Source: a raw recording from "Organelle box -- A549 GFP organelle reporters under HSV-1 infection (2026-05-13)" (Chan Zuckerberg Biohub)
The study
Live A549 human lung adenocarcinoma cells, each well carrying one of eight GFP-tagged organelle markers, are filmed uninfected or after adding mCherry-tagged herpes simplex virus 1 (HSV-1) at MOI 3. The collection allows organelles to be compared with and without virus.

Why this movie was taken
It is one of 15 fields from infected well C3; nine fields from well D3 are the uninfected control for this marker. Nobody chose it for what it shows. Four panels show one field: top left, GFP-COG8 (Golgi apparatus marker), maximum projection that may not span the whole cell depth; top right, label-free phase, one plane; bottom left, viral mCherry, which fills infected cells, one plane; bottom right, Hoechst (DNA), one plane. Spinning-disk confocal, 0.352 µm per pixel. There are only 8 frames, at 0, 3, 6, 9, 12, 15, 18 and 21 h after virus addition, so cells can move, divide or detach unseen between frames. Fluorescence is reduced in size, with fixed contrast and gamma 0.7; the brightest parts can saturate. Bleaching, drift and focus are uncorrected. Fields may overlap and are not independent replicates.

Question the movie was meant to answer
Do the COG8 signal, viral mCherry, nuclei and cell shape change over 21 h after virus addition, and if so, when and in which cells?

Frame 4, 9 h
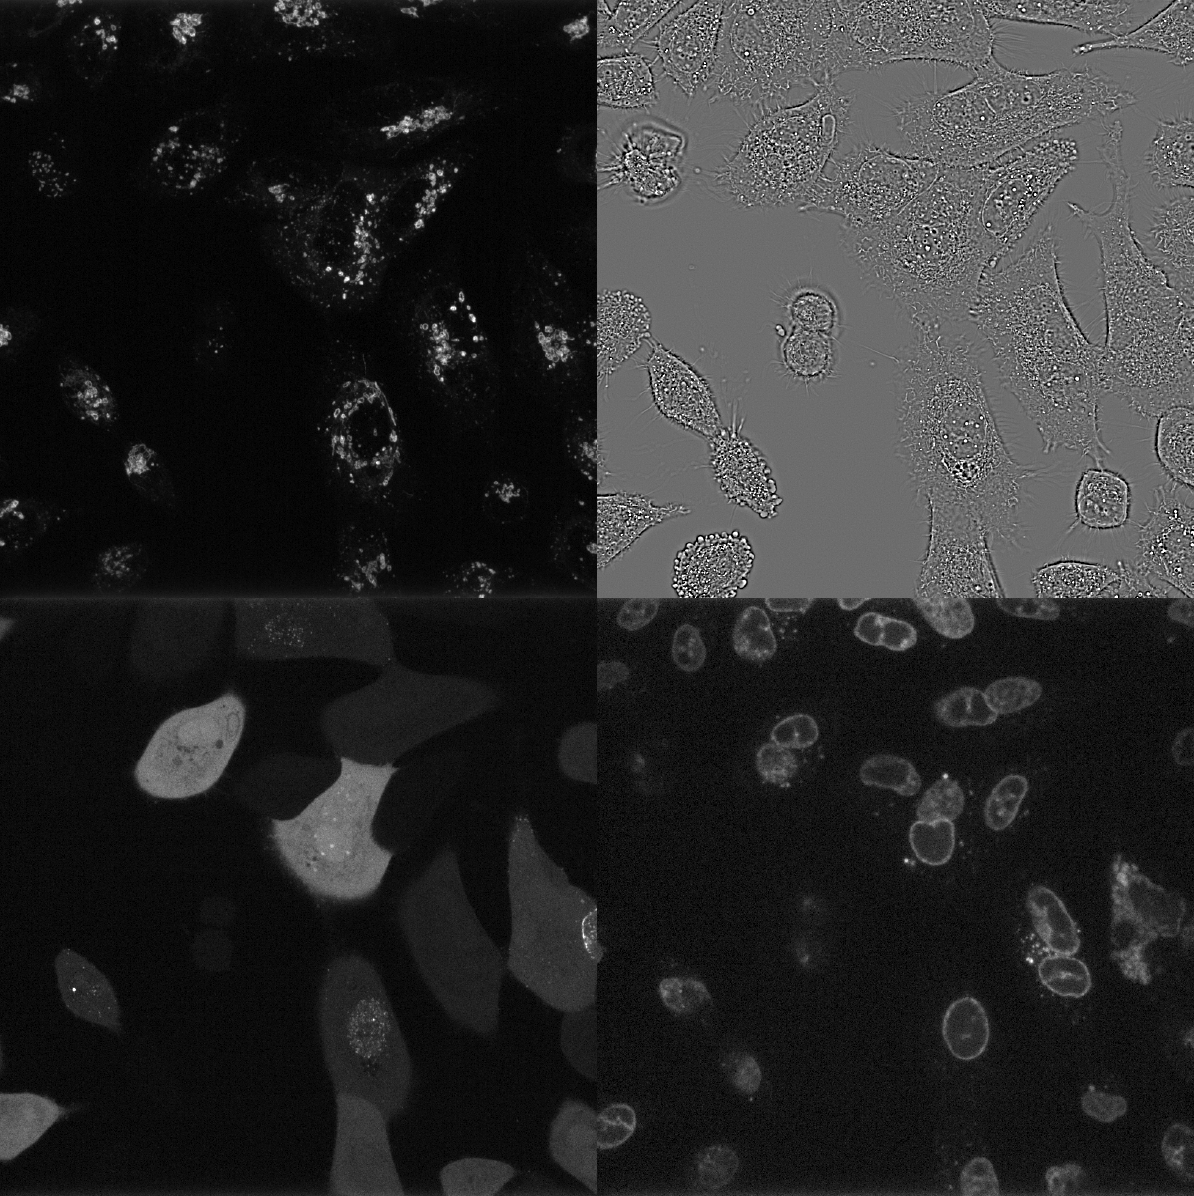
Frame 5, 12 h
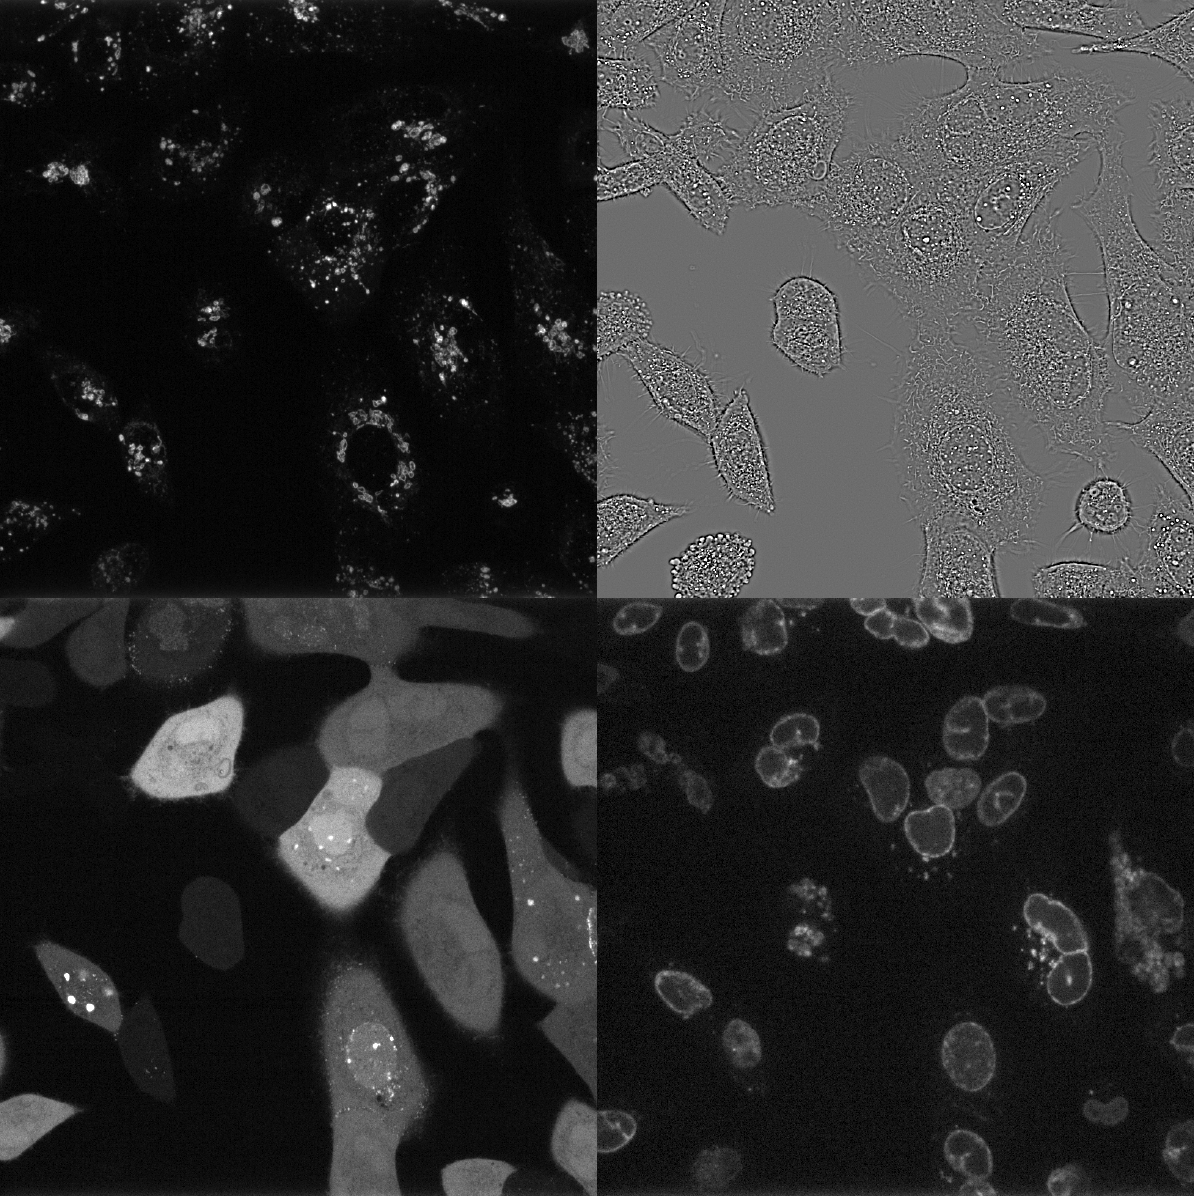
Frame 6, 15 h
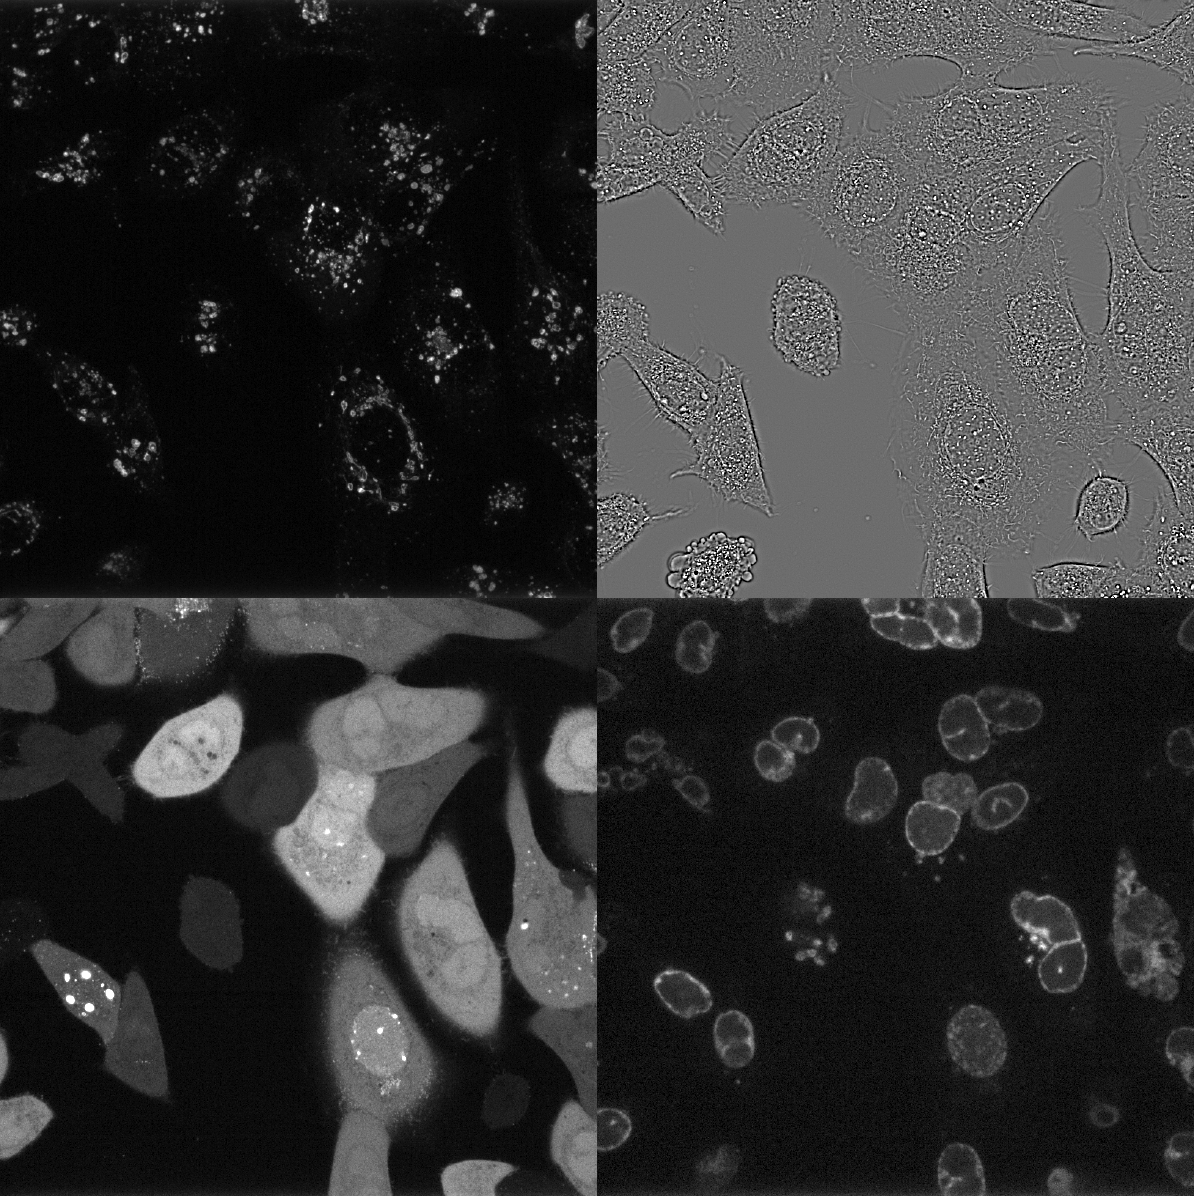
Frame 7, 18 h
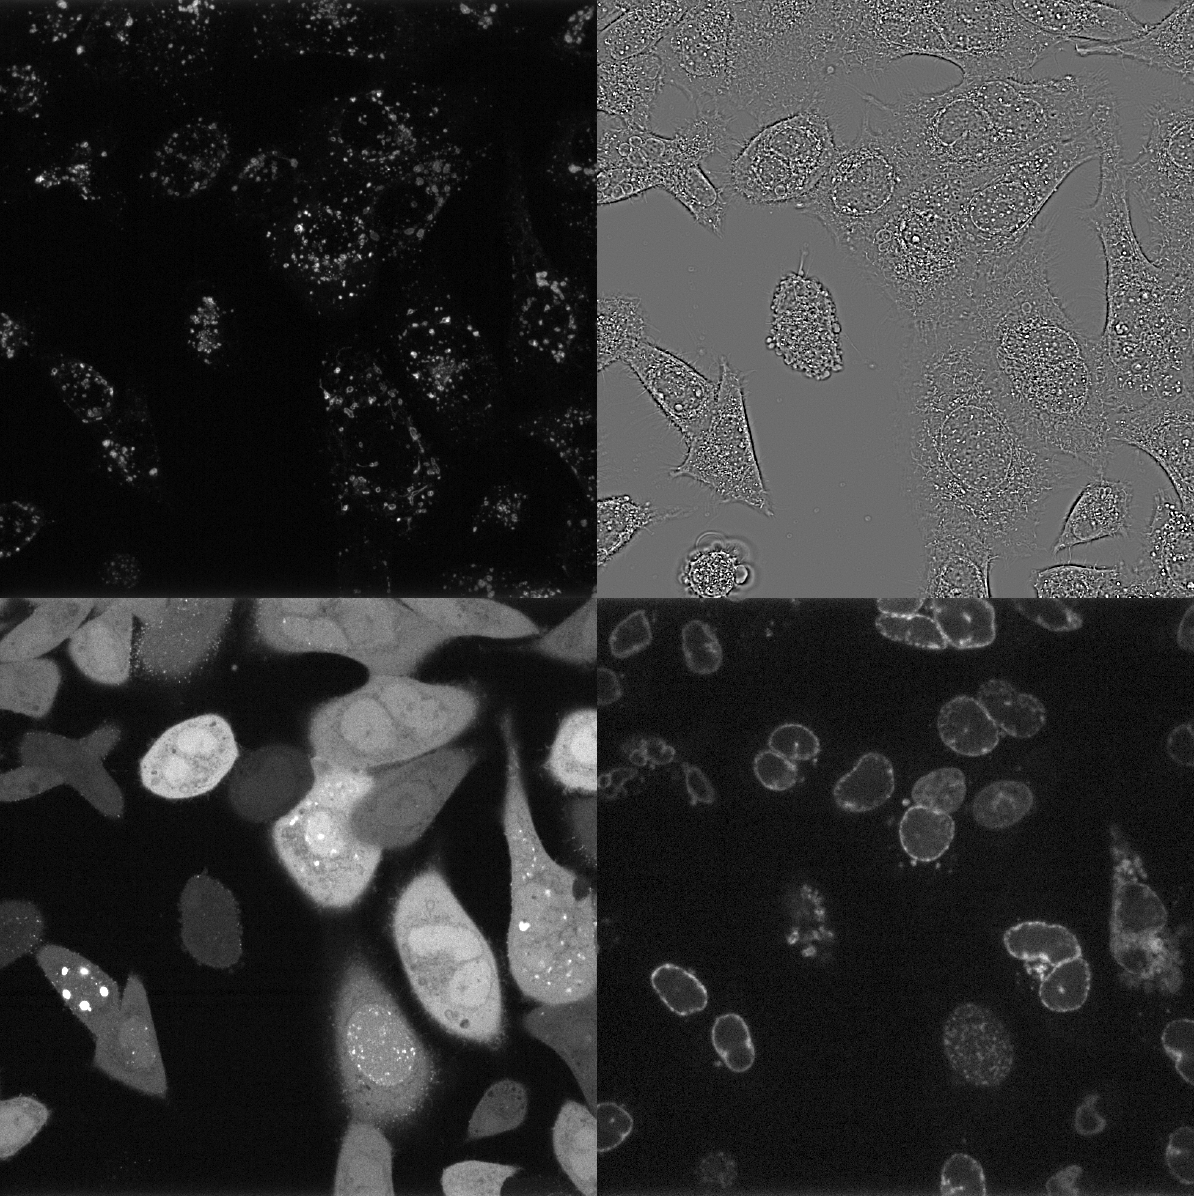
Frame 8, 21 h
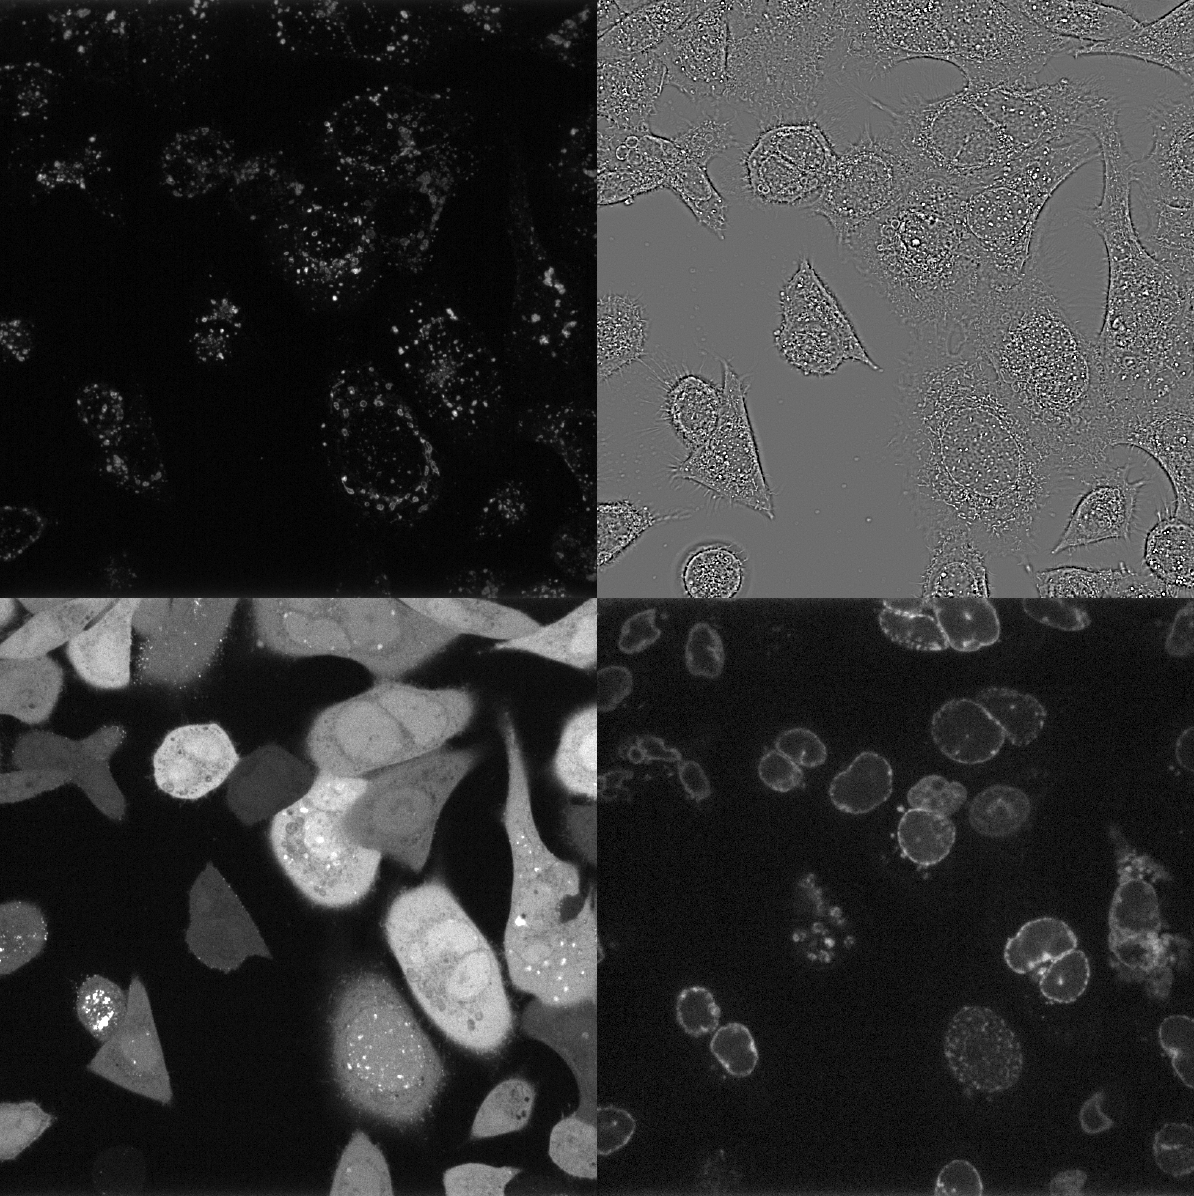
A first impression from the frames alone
Nuclear mCherry foci coarsen and then turn into many small foci in two cells on different clocks. Seen: the gap-edge nucleus has fine mCherry puncta at 9 h, a few large foci at 12-15 h, and many small foci at 18-21 h. The spindle cell keeps a few very large blobs at 12-18 h, then holds a dense pack of smaller foci at 21 h as it rounds. Inference: the foci may be condensates or protein aggregates that coarsen, then fragment or dissolve when the nuclear interior changes, for example through capsid release, loss of a scaffold or nuclear remodelling. The repeat in a second cell makes one-off sampling less likely, but each panel is a single plane and rounding moves material into it.

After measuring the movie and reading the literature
A few nuclear viral blobs lose their shape
In 2 of 9 herpes-infected cells followed, compact blobs of red viral signal in the nucleus became irregular clumps and specks late in infection; three others kept compact blobs, and four could not be judged cleanly.

What cannot be tested comes first. mCherry and Hoechst are single slices every 3 h, bright foci saturate and the tagged protein is not named. Whether any one blob fragments, and why, is therefore open. A projection is not involved, because mCherry is one plane, but a moving plane could have produced part of the pattern, as could saturation that merges neighbours.

The first reader saw nuclear foci coarsen and then turn into many small ones in two cells. The gap-edge cell fails as independent evidence: its foci do get smaller and more numerous (9 then 19), but the Hoechst rim disappears in the same frames and speckles cover the nuclear face, as if the section moved to the surface.

The spindle cell holds up better. Five compact bodies beside the chromatin at 15-18 h are replaced at 21 h by an irregular clump and specks, with a Hoechst ring still visible. Solidity falls at every threshold, for example 0.93 to 0.75, and blurring or dimming the earlier frame by software does not reproduce this. Yet the area-weighted mean size rises (8.4 to 11.9 um2) and the saturated area falls, so 'large became small' is too simple.

One cell in C_3_14 is the only other clean case. Compact at 12 h, branched at 15 h while still spread, and mostly small specks by 21 h, with a visible ring throughout. It is not monotonic: at 15 h the bodies are bigger, and at 18 h compact pieces return.

In all, nine cells with compact foci were followed in four infected movies from one well. Two lose shape cleanly, four cannot be judged because of section, rounding, crowding or the image edge, and three keep compact foci. The cells were hand-picked, so this is a count, not a frequency. Two uninfected movies have no foci.

The most likely reading, by inference, is aggregation of a tagged viral structural protein followed in some cells by loss of compact form. Deformation of the contracting nucleus, or new small foci replacing old bodies, remain open.

The nearest paper I opened, PMC3432071, describes large nuclear aggregates of tagged VP26 in fixed cells. A review, PMC4664988, calls them dead-end. Their late change within one living cell was not in the passages I read, but de Oliveira 2008 was not available to me. What is left is a lead from two cells, worth short-interval stacks but not a new mechanism.

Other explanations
1. Single-plane resampling. Main cause in A about 65%; possible in E and I. In B and C about 20%: the ring persists and blur or dimming does not lower solidity in B, but a true axial shift cannot be simulated from one slice, and new bodies could enter the plane.
2. Nuclear deformation and crowding push bodies together into an irregular clump. About 25% in B, where the mean size rises as the nucleus contracts; less in C, spread at 15 h.
3. New small foci form while old large bodies shrink, leave the plane or disperse. About 25%; fits the lost saturated area in B and the later fall in C. Not excluded.
4. Liquid-like condensates that coarsen and then dissolve, as the reader proposed. About 15%. Growth is seen in B and G, but no fusion or exchange was measured.
5. Saturation or display scaling. Prevents amounts; can merge neighbours into one irregular object. B's drop in solidity remains in saturated pixels alone (0.93 to 0.80), but saturation hides internal structure.
6. Cell death, especially in B. Untested; C stays attached with a Hoechst ring for 6 h after its change.
The percentages overlap because causes can act together.

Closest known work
PMC3432071 (opened), the nearest: tagged VP26 forms large nuclear aggregates depending on tag, cell type and time, resembling assemblons and often lacking capsids; large ones occasionally appear made of smaller entities. Same: round nuclear viral bodies in some cells. Differs: fixed cells to 12 h (19.5 h for CLEM); no reversal within one cell in the passages read. What is left as new is the late loss of compact shape in the same cell, here in 2 of 9.
PMC4664988 (opened in part): review; assemblons are dead-end aggregates whose size and number depend on tag and expression. No late break-up in passages read.
PMC8673650 (opened in part): live VP26-mCherry with Hoechst at 4, 8, 12 h, single mid-nuclear plane; tracks capsids for seconds, not bodies over hours.
PMC12716837 (opened in part): eYFP-VP26 puncta and clusters in frozen cells at 16 h; no time course per cell.
PMC9147375 (search abstract only): cytomegalovirus replication compartments proposed to become heterogeneous; different structure.
de Oliveira 2008 and Ward 1996 were met only through citations and were not read; de Oliveira is live imaging and could contain this.

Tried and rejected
First segmentation by Hoechst mask and local background: masks took in neighbours in B and E and merged touching bodies; replaced by hand-placed windows and several thresholds. Focus count alone depends on threshold. Solidity is not specific at low threshold: F falls to 0.61 at +0.2 because speckled nuclear areas merge, yet its main body stays at 0.87-0.94 at higher thresholds. In A solidity does not fall (0.93 at 15 h, 0.95 at 18 h at +0.2). In E it dips to 0.76 at +0.2 but is 0.92-1.00 at higher thresholds, so E shows shrinkage, not irregularity. Automatic cell area failed because cells merged; rounding is judged by eye. Focus-Hoechst association was 3-4 SD above shifted masks in A at 12-15 h and near zero later; few foci, support only. The blur test printed only for B before output was cut, so it is not claimed for C. Earlier wording that bright area is conserved in B was withdrawn.

